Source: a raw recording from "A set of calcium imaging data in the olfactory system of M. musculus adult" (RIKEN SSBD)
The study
In vivo two-photon GCaMP imaging of the adult mouse olfactory system (sensory neurons, their axon terminals in glomeruli, and mitral/tufted cells), comparing activity during nasal airflow and during odors at several dilutions.

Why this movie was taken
It is one trial of a series pairing benzaldehyde or valeraldehyde (1:100) with continuous or periodic airflow. Here: benzaldehyde, continuous airflow (both inferred from file labels; the odor itself may be pulsed). Another trial has the same caption. The signal is from mitral/tufted cells in the olfactory bulb, inferred to be dendrites in glomeruli; the GCaMP variant is not recorded. Both panels show the same 509 x 24 µm strip (0.66 µm per displayed pixel). Top: gray fluorescence, fixed contrast, lightly smoothed. Bottom: dF/F against the mean of 47-52 s, 4 µm blur: black no change, red +30%, yellow +80%, white +150% or more, blue -25%, cyan -50%. 207 frames, 0.106 s apart, each the mean of 3 scans, cover 47.0-68.8 s of a 76 s recording. Odor onset, about 54 s, is only inferred from other timing in the series; its end is unknown. There is no breathing trace, no motion or bleaching correction, and detector offset is not subtracted. The recording was not chosen for its content and may be uneventful.

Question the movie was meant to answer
Does mitral/tufted fluorescence change around the time of the odor under continuous airflow, and if so where, when and in which direction?

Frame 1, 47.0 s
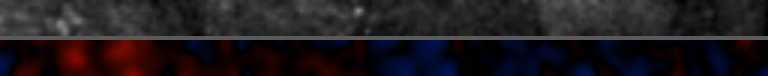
Mitral and tufted cells are the olfactory bulb's output neurons. Each typically sends one apical dendrite into a single glomerulus, where its tuft receives glutamate from sensory axons that all express the same odorant receptor. Periglomerular, short-axon and granule cells inhibit these outputs, so an odor can excite one glomerulus's cells while suppressing another's. GCaMP reports the calcium that enters with spikes and synaptic depolarization, smoothed by the indicator's kinetics. Some sensory neurons also respond to air pressure, so flow alone can drive the bulb. Holding airflow continuous probably weakens rhythmic, breath-like input and asks what benzaldehyde adds to that steady drive.

The cells are now in their pre-odor state, about 7 s before the inferred onset. Resting fluorescence is uneven: broad, finely textured patches, probably tufts in neighbouring glomeruli, are separated by dimmer tissue, and a few bright grains may be thick dendrites or small cell bodies. Activity is not perfectly flat. Two adjacent spots in the patch with the brightest grains sit about 15% above their own baseline mean, while a mid-strip territory lies slightly below its mean. This suggests local spontaneous or airflow-driven activity, though one frame cannot exclude noise or slight tissue movement.

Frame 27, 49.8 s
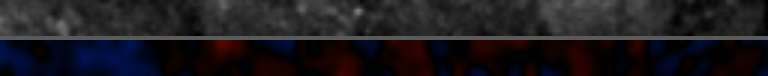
The cells remain in their pre-odor state, and no territory settles at a new calcium level. The most changeable is the end patch with the brightest grains: the rise noted at 47.0 s has become a mild dip by 47.4 s, recovers modestly around 48.4–48.9 s, climbs again to about 8% above baseline at 49.4–49.5 s, then falls just below baseline by 49.8 s. Much of this roughly 100 µm territory tends to move together, while other patches wax and wane on their own schedule; the sharply bordered patch nearer the opposite end has its own brief rise of about 8% at 48.2 s.

That grouping would fit mitral/tufted tufts sharing one glomerulus's input, with ongoing sensory drive and local inhibition nudging their calcium up and down. The tissue barely shifts sideways, but small focus changes and noise could add to swings this weak, and no clear rhythm can be established. The earlier hot spots and mid-strip dip were therefore transient, not lasting differences between glomeruli. An odor response would have to outlast or exceed swings of less than 10% averaged over a territory, or up to about 18% in single spots.

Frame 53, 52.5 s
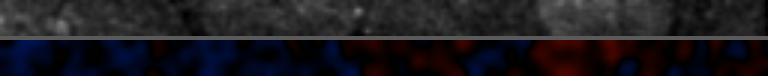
The mitral/tufted cells are still in their pre-odor state, about 1.5 s before the inferred onset, and no territory holds a new calcium level. The sharply bordered, evenly bright patch nearer the opposite end from the bright grains, about 85 µm wide, fits a single glomerulus. Its calcium rises by only about 3% at 50.7 s, hovers at or just below baseline from 51.0 to 52.3 s, then rises by about 3% again at 52.5 s, while the grain-bearing end patch is about 2% low.

These swings are weaker than the 8% rises near 48–49.5 s. Tufts sharing one glomerulus's input may be responding together to ongoing airflow or spontaneous drive, but a small focus shift or noise could look the same. A bright grain in the end patch also rises by about 5% at 50.6–50.7 s and is back by 50.8 s, too brief to call a calcium event. The interval therefore shows a quiet baseline, and anything in it would still precede the inferred odor.

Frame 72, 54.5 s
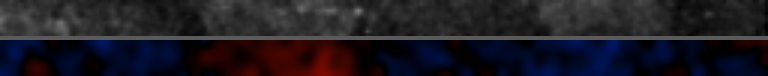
Mitral/tufted tufts in one territory may be starting to respond to benzaldehyde, about half a second after the inferred odor onset. The patch between the dark gap beside the grain-bearing end patch and the bright mid-strip grain was about 4% below baseline at 54.2 s. By 54.5 s it averages about 6% above, and up to about 12% in its stronger parts toward the mid-strip grain. The rise is small but fills about 100 µm and largely stops at the patch's edges, while its neighbours stay near or slightly below baseline. That fits one glomerulus's tufts taking up calcium as their shared sensory axons release glutamate. The borders stay in place, which argues against sideways movement, but a focus shift or another spontaneous swing remains possible until the rise persists.

The sharply bordered patch's earlier rise did not last: it fell about 5% below baseline by 53.1 s, so it was probably background fluctuation. The end patch dips further, to about 9% below at 53.9 s, and has about half recovered by 54.2 s, too brief to call odor-evoked inhibition.

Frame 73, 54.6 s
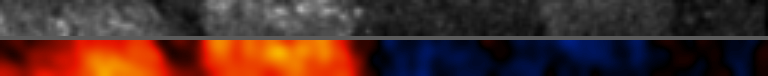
Mitral/tufted tufts in two neighbouring territories are now strongly activated, most likely by benzaldehyde reaching the receptors of their sensory axons. The patch that began rising at 54.5 s has jumped from about 6% to about 45% above baseline. The grain-bearing end patch, slightly low a tenth of a second ago, now averages about 30%, from under 10% at its far edge to nearly 60% on the side facing the dark gap. So the first patch leads by about one frame, perhaps through earlier or stronger receptor drive.

Both rises far exceed the pre-odor swings of under 10%. The gap between them changes little, and the tufts keep their positions, which makes movement or a focus shift unlikely. Such a steep, territory-wide rise fits near-synchronous glutamate release and spiking among cells sharing a glomerulus, probably amplified by dendritic coupling.

Territories beyond the mid-strip grain stay slightly below baseline, as before, so inhibition there is not shown. Whether the response is sustained remains open.

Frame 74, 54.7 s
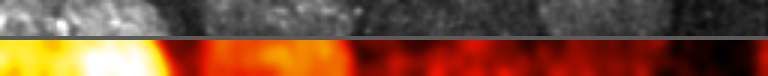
Mitral/tufted tufts in the grain-bearing end patch have overtaken the territory that responded first. In a tenth of a second their average calcium signal climbs from about 30% to about 115%, and reaches 150% or more on the side facing the dark gap. The far edge, barely raised before, has now joined in, so nearly the whole patch is active. This fits a strong, still-growing sensory volley, probably amplified by excitation spreading among tufts sharing the glomerulus.

The first patch has almost stopped rising, at about 45–50%, so an earlier start did not mean a larger response. Its sensory input may have peaked, or periglomerular inhibition may be limiting it; one frame cannot tell.

Territories beyond the mid-strip grain, including the sharply bordered patch, switch from slightly low to roughly 15–20% above baseline. That is about twice the largest pre-odor swing and fills both territories at once, so it is probably the start of their excitation, although out-of-focus light could contribute. It gives no support for inhibition there.

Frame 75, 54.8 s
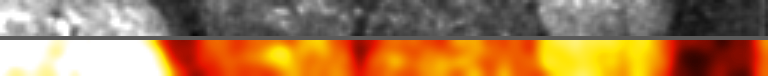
Mitral/tufted tufts across most of the strip are now active, with glomeruli joining at staggered times. The sharply bordered patch jumps from about 10–20% to about 70–85% above baseline in one frame. Its rise fills the patch and falls away steeply at the border, beyond which dim tissue stays much closer to baseline. That fits one glomerulus's tufts being driven together, and argues against a field-wide brightness change. Its neighbour on the mid-strip side climbs to about 40–60%, so the weak rises at 54.7 s were probably the start of real recruitment.

The end patch is now at or above 150% nearly throughout, where the display saturates and hides any further growth. The first patch has resumed rising, to about 50–70%, so its pause was not a peak.

Receptors with different benzaldehyde sensitivity probably bring their glomeruli to threshold at different moments, within about 0.3 s; lateral excitation could contribute. No territory shows inhibition.

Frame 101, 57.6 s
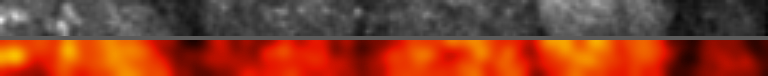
Mitral/tufted tufts now answer in a train of separate volleys rather than a steady plateau, repeating every 0.6 s from the first response onward. The first patch, only about 54% in its opening volley, peaks at 80–85% near 55.4, 56.0, 56.6 and 57.2 s and drains to about 25% or less between. The end patch follows about 0.13 s later each time, from about 145% down to 130%, with troughs near 45–55%. The sharply bordered patch comes another 0.1 s behind, and the mid-strip neighbour is usually last.

Adaptation differs between glomeruli. The sharply bordered patch opens at about 115% near 55.0 s and settles to 60–70%. The mid-strip neighbour drops from about 65% to 33%, then begins to grow again. Even the dim tissue beyond the sharply bordered patch joins, reaching about 45% at 55.0 s before fading to weak pulses.

Such alternation cannot be a uniform focus shift. No 0.6 s rhythm was present before the odor, so a breathing rhythm alone would not explain it; odor arriving in 0.6 s pulses fits best, although breathing that becomes effective only with odor is not excluded. In other mice, mitral/tufted cells do follow odor pulses (PMC9145232). Receptor-specific delays and local inhibition probably set each glomerulus's phase. No territory falls clearly below baseline.

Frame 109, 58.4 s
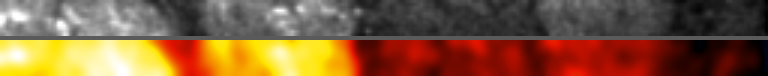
Mitral/tufted tufts keep repeating a rapid, ordered sequence in which each glomerulus has its own phase. The first patch jumps from about 25% to 75–80% above baseline at 57.7–57.8 s, sinks to about 18% by 58.1 s, then surges again by 58.3 s. The end patch follows roughly 0.1–0.2 s behind, near 130% at 57.9 s and rising again at 58.4 s. The sharply bordered patch and the mid-strip neighbour swell last, around 58.0–58.1 s, as the first patch empties.

The spacing stays at 0.6 s, as regular as in the preceding volleys. Such clocklike return fits pulses of odor carried on the steady airflow better than free breathing, though there is neither a breathing nor an odor trace to settle it. Steep rises suggest synchronized sensory volleys; the lags probably reflect receptor-specific drive and local inhibition. In other mice much of the diversity in response timing already exists in the sensory input, and glomerular inhibition widens it (PMC6597857). No patch falls clearly below baseline.

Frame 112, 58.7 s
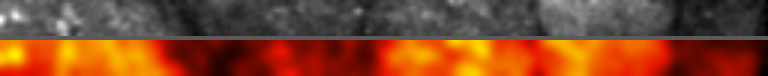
Mitral/tufted tufts complete another round of the same sequence, so each glomerulus's phase is reproducible. The first patch is already emptying, from about 80% above baseline at 58.4 s to about 15% by 58.7 s. The end patch peaks at 58.5 s, averaging nearly 130% and highest on the side facing the dark gap, then falls to 40–70%. The sharply bordered patch rises at 58.5 s, and its mid-strip neighbour follows about one frame later, reaching 35–70%. That splits the pair I had grouped together.

Peaks return 0.6 s after the last cycle's, again with no visible change of pace, as repeated odor pulses would produce. The first patch's fast collapse suggests sensory input stops abruptly, probably helped by presynaptic and periglomerular inhibition; it also shows that the indicator can follow sub-second decay in these tufts. The late patches rise as the first falls, but delayed receptor drive explains that without release from lateral inhibition.

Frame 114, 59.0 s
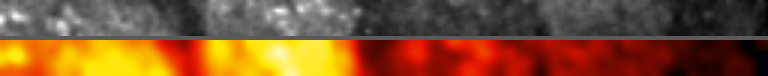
Mitral/tufted tufts in the first patch start another cycle, about 0.6 s after their surge at 58.3 s, keeping the same clocklike pace that pulsed odor would impose. Their calcium climbs from about 15% above baseline at 58.7 s to about 55% by 58.9 s and 80% by 59.0 s, matching the earlier peaks, so the volley neither fades nor grows. The rise stops steeply at the mid-strip grain, as expected if receptor-matched axons excite only their own glomerulus. Fine grains, probably thick dendrites or small cell bodies, emerge within it, and the largest increases, above 100%, overlie them.

The end patch keeps declining to about 40% at 58.9 s, then rebounds to 50–85% one frame later, preserving its lag. The mid-strip neighbour and the sharply bordered patch fall to about 15–25% as the first patch fills. Lateral inhibition could hasten that fall, but the end of their own sensory volley is enough, and both remain above baseline.

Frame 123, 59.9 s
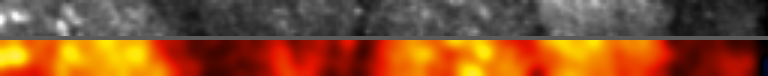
Mitral/tufted tufts run through two nearly identical cycles, so the sequence is stable about 5 s after the inferred odor onset. The first patch falls to about 25% above baseline by 59.3 s, refills to nearly 80% at 59.6 s and empties again by 59.9 s. The end patch peaks about 0.1 s behind, averaging nearly 130% at 59.1–59.2 and 59.7 s. The sharply bordered patch then rises, and the mid-strip neighbour follows, both averaging 50–55%.

Adaptation is glomerulus-specific: the first and end patches have lost little, the sharply bordered patch is at less than half its opening 115%, and the mid-strip neighbour has climbed steadily from the 33–40% of its second to fourth volleys. Glutamate input to mitral/tufted cells can adapt or facilitate in this way from one inhalation to the next (PMC8059884), so the difference may arise before the tufts.

The order ignores distance: the neighbour touching the first patch peaks last, after the farther sharply bordered patch. That argues against excitation spreading across the tissue and favours glomerulus-specific timing, probably set by receptor drive and local inhibition. The unchanged 0.6 s period again suits pulsed odor.

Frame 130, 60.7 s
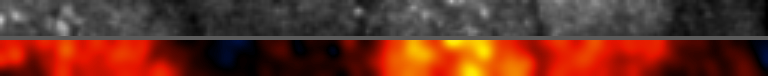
The mitral/tufted tufts complete one more ordered cycle, their tenth, but the next wave is late. The first patch peaks at about 75% above baseline at 60.1–60.2 s, and the end patch follows at 60.3 s, averaging about 125% and reaching 150% in places. The sharply bordered patch peaks a little lower than last time, near 50% at 60.4 s, and the mid-strip neighbour follows at 60.5 s, reaching about 60%, its largest peak since the opening volley.

The first patch should be filling again by 60.7 s, yet it has drained to baseline. Because the ten volleys kept such regular time, the simplest reading is that the odor pulses have stopped; a longer breath would look the same for a moment, and the next rise, or its absence, should help distinguish them. The slight dip below baseline beside the dark gap is no larger than pre-odor swings, so it does not show suppression.

The mid-strip neighbour stays near 50% while the first patch is silent. Lateral inhibition from the first patch may normally hasten its fall, but a prolonged late-phase input would look the same.

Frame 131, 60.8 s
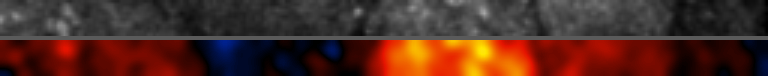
Mitral/tufted tufts in most glomeruli keep emptying of calcium because the next sensory volley still has not arrived, about 0.6 s after the first patch's last peak. In one frame the end patch falls from about 30% above baseline to about 12%, below the 40–55% troughs of earlier cycles. Those raised troughs were therefore probably calcium left over when volleys came sooner, rather than a separate tonic response. The sharply bordered patch drops from about 29% to 16%.

The mid-strip neighbour alone holds near 50%, about 0.2 s after its peak of 60%; at the same point in earlier cycles it had lost half its signal. Since the same indicator drains quickly in the other glomeruli, its tufts are probably still taking in calcium, through prolonged receptor input or persistent dendritic depolarization. This contrast argues against a focus shift.

The first patch now averages about 2% below baseline, deepest beside the dark gap at up to about 8%. Inhibition could produce it, but pre-odor swings were as large. The end of the odor pulses remains the simplest explanation of the pause, with a longer breath possible.

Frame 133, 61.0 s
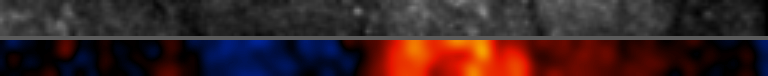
Mitral/tufted tufts are now separating into three states during the pause, with no new sensory volley about 0.8 s after the first patch's last peak. The end patch finishes draining, from about 12% above baseline to zero, which fits its raised troughs being calcium carried over between closely spaced volleys.

The first patch's dip, partial at 60.8 s, now fills the territory at about 7% below baseline and stops near its borders. Its spread makes suppression more plausible than before, probably through periglomerular inhibition. However, this territory already sat about 3–4% low just before the odor, so the added drop is small, and simply losing some airflow- or odor-driven input would look the same. In other mice, falls in mitral/tufted calcium nearly always accompany a fall in glutamate input (PMC8059884). Bleaching alone should not be this patch-specific.

The mid-strip neighbour declines only to about 35%. In earlier cycles it fell faster as the first patch refilled, so its slow decline fits lost lateral inhibition or prolonged receptor input. With a whole cycle now skipped, the end of the odor pulses is more likely than one long breath.

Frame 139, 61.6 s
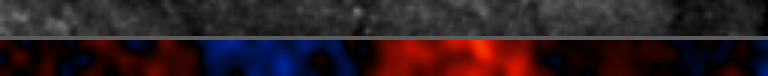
The mitral/tufted tufts stay without a new sensory volley for about 1.5 s after the first patch's last peak, more than two cycles at the earlier pace. Ten regular volleys followed by silence fit an odor pulse train that has ended; a breathing pause is still possible but now needs a coincidence.

The mid-strip neighbour drains slowly: about 35% above baseline at 61.0 s, it holds near 30% until 61.3 s and then drops to about 18% by 61.6 s. Spots overlying its brighter grains, probably thick dendrites or small cell bodies, stay highest. Because the end patch emptied much faster, these tufts probably keep receiving input or stay depolarized.

The first patch remains about 6–8% below baseline across nearly its whole width, whereas the end patch only hovers around zero. This patch-specific dip has outlasted a full cycle, which strengthens the case for a real fall in calcium. Suppression is one cause, but it lies only about 4% below the level just before the odor, and loss of sensory drive would look the same.

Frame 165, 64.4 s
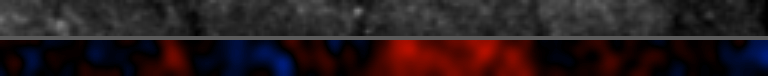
Mitral/tufted tufts in the mid-strip neighbour sustain their activity alone, while no ordered volley is seen in the other glomeruli for nearly 3 s. Rather than emptying further, this territory recovers from about 18% above baseline at 61.6 s to about 30% at 62.8 s. It holds near 25% until 63.9 s, strongest over its brighter grains, then drops to about 14% by 64.4 s. Calcium left from the last volley would not be expected to rise again by itself, so these tufts must be driven anew or stay depolarized. In other mice, glutamate input to some glomeruli falls back only slowly after an odor ends (PMC8059884), so lingering benzaldehyde on a sensitive receptor is a good candidate; prolonged dendritic depolarization is another.

The first patch's dip shrinks to about 4% below baseline within a fifth of a second, by 61.8 s, and is only patchy by 64.4 s. That is the level it had just before the odor, so the extra fall lasted roughly a second. This recovery argues against bleaching as its cause and fits waning inhibition or returning airflow drive. It happens while the neighbour is still strongly active, so that activity alone does not explain the dip.

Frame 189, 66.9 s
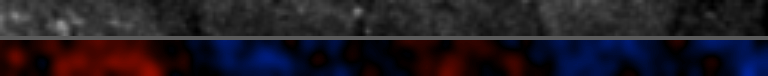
The mid-strip neighbour's mitral/tufted tufts are finally losing their prolonged response, more than 6 s after the last ordered volley. Their calcium averages about 10–16% above baseline until 65.2 s, falls to about 8–10% by 65.6 s, then drifts to about 3% by 66.9 s, with only weak patches left. The same tufts emptied much faster between volleys, so this slow fade probably follows dwindling receptor input or dendritic depolarization rather than the indicator's own decay. Lingering odor being cleared would fit.

The end patch rises to about 8–9% across much of its width at 66.9 s, the size of its pre-odor swings. This could be returning spontaneous or airflow-driven activity, not a new volley.

The first patch fluctuates between baseline and about 5% below it, much as it did just before the odor, so no suppression is shown here. The sharply bordered patch and the dim tissue beyond it have drifted to a similar 4–6% below baseline; mild bleaching or slow focus drift could do that as well as lost drive.

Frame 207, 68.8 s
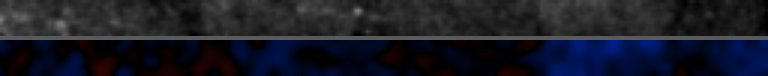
The mitral/tufted tufts have largely returned to their pre-odor state, with weak independent swings and no new ordered volley about 8 s after the last one. The end patch's rise of 8–9% fades over about 0.6 s, dips to about 7% below baseline at 68.2 s, then returns near zero. It was therefore a background swing, probably spontaneous or airflow-driven, not a restarting response. The mid-strip neighbour keeps a faint elevation of 2–3% until about 67.6 s, then flickers around zero, so its prolonged response is essentially over.

The first patch is back at baseline by 68.2 s and only about 2% low at 68.8 s. The sharply bordered patch instead stays about 4–11% low, with the dim tissue beyond it about 3–5% low. Lost baseline drive or delayed inhibition could explain this, but because the dip crosses the border, slow focus drift or uneven bleaching is equally plausible.

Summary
Mitral and tufted cells carry the olfactory bulb's output. Their apical tufts usually sample one glomerulus, where matched sensory axons excite them and local interneurons shape the timing. From 47.0 to about 54.4 s, four glomerulus-like territories showed only weak swings, under 10% of baseline. The first patch rose at 54.5 s, the end patch reached 150% or more above baseline in places by 54.7 s, and the sharply bordered patch and mid-strip neighbour joined clearly at 54.8 s.

Activity came in ten volleys, one every 0.6 s, from the first response to 60.5 s. After the opening volley the order held: first patch, end patch about 0.13 s later, sharply bordered patch, then mid-strip neighbour about 0.3 s after the first. No such rhythm is seen before or after. With its clocklike pace and ten rounds, this fits pulsed odor on steady airflow much better than breathing, although neither was recorded. By 61.0 s the end patch had emptied and the first patch lay about 7% below baseline, while the mid-strip neighbour stayed active, fading by about 67.5 s. By 68.8 s most tufts were near their pre-odor state.

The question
Partly answered. Mitral/tufted fluorescence clearly increases around the inferred odor time: nothing lasting at 47.0 s, first rise at 54.5 s, strong activation at 54.7–54.8 s. All four main territories respond, most strongly the end patch; the dim tissue beyond the sharply bordered patch reaches about 45% at 55.0 s, then pulses weakly. The 58.7 s frame shows late-phase territories active as the first patch empties. Decreases are weak: the first patch's dip at 61.0 s is about 4% below its level just before the odor, and the sharply bordered patch's late dip could be drift. A second trial with the same caption repeats the 0.6 s volleys, the early first and end patches and the lingering mid-strip activity, but its sharply bordered patch barely responds. With periodic airflow, a companion benzaldehyde trial already pulses every 0.6 s before odor; here continuous airflow leaves no detectable rhythm until the odor. Odor times are inferred and there is no odor-free trial, so the cause of the rise is not proven.

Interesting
1. Glomeruli keep a fixed order that ignores distance: the neighbour touching the first patch peaks last (57.7–60.5 s). They also adapt differently, the sharply bordered patch halving while the mid-strip neighbour regrows. Receptor-specific drive and inhibition may set both. The order is convincing, its cause uncertain. Record breathing and odor valve timing, image the sensory axons, and vary concentration.

2. The mid-strip neighbour outlasts the others by several seconds and partly recovers at 61.6–63.0 s (61.0 s frame). It lingers in the second continuous-airflow trial too, but in the periodic-airflow trial it is below baseline during most of the odor and does not linger. Persistent odor on a sensitive receptor or dendritic depolarization could sustain it. The persistence is clear, the mechanism a guess. Compare glutamate release with tuft calcium, and measure odor clearance.

3. The first patch falls below baseline after its last volley, filling its territory at 61.0 s and easing within about a second. In the periodic-airflow trial this same patch is strongly driven by air pulses, so lost airflow drive is as good a candidate as inhibition. I am moderately sure of the dip, but not of suppression. Repeat trials, stop airflow without odor, and block GABA receptors locally.

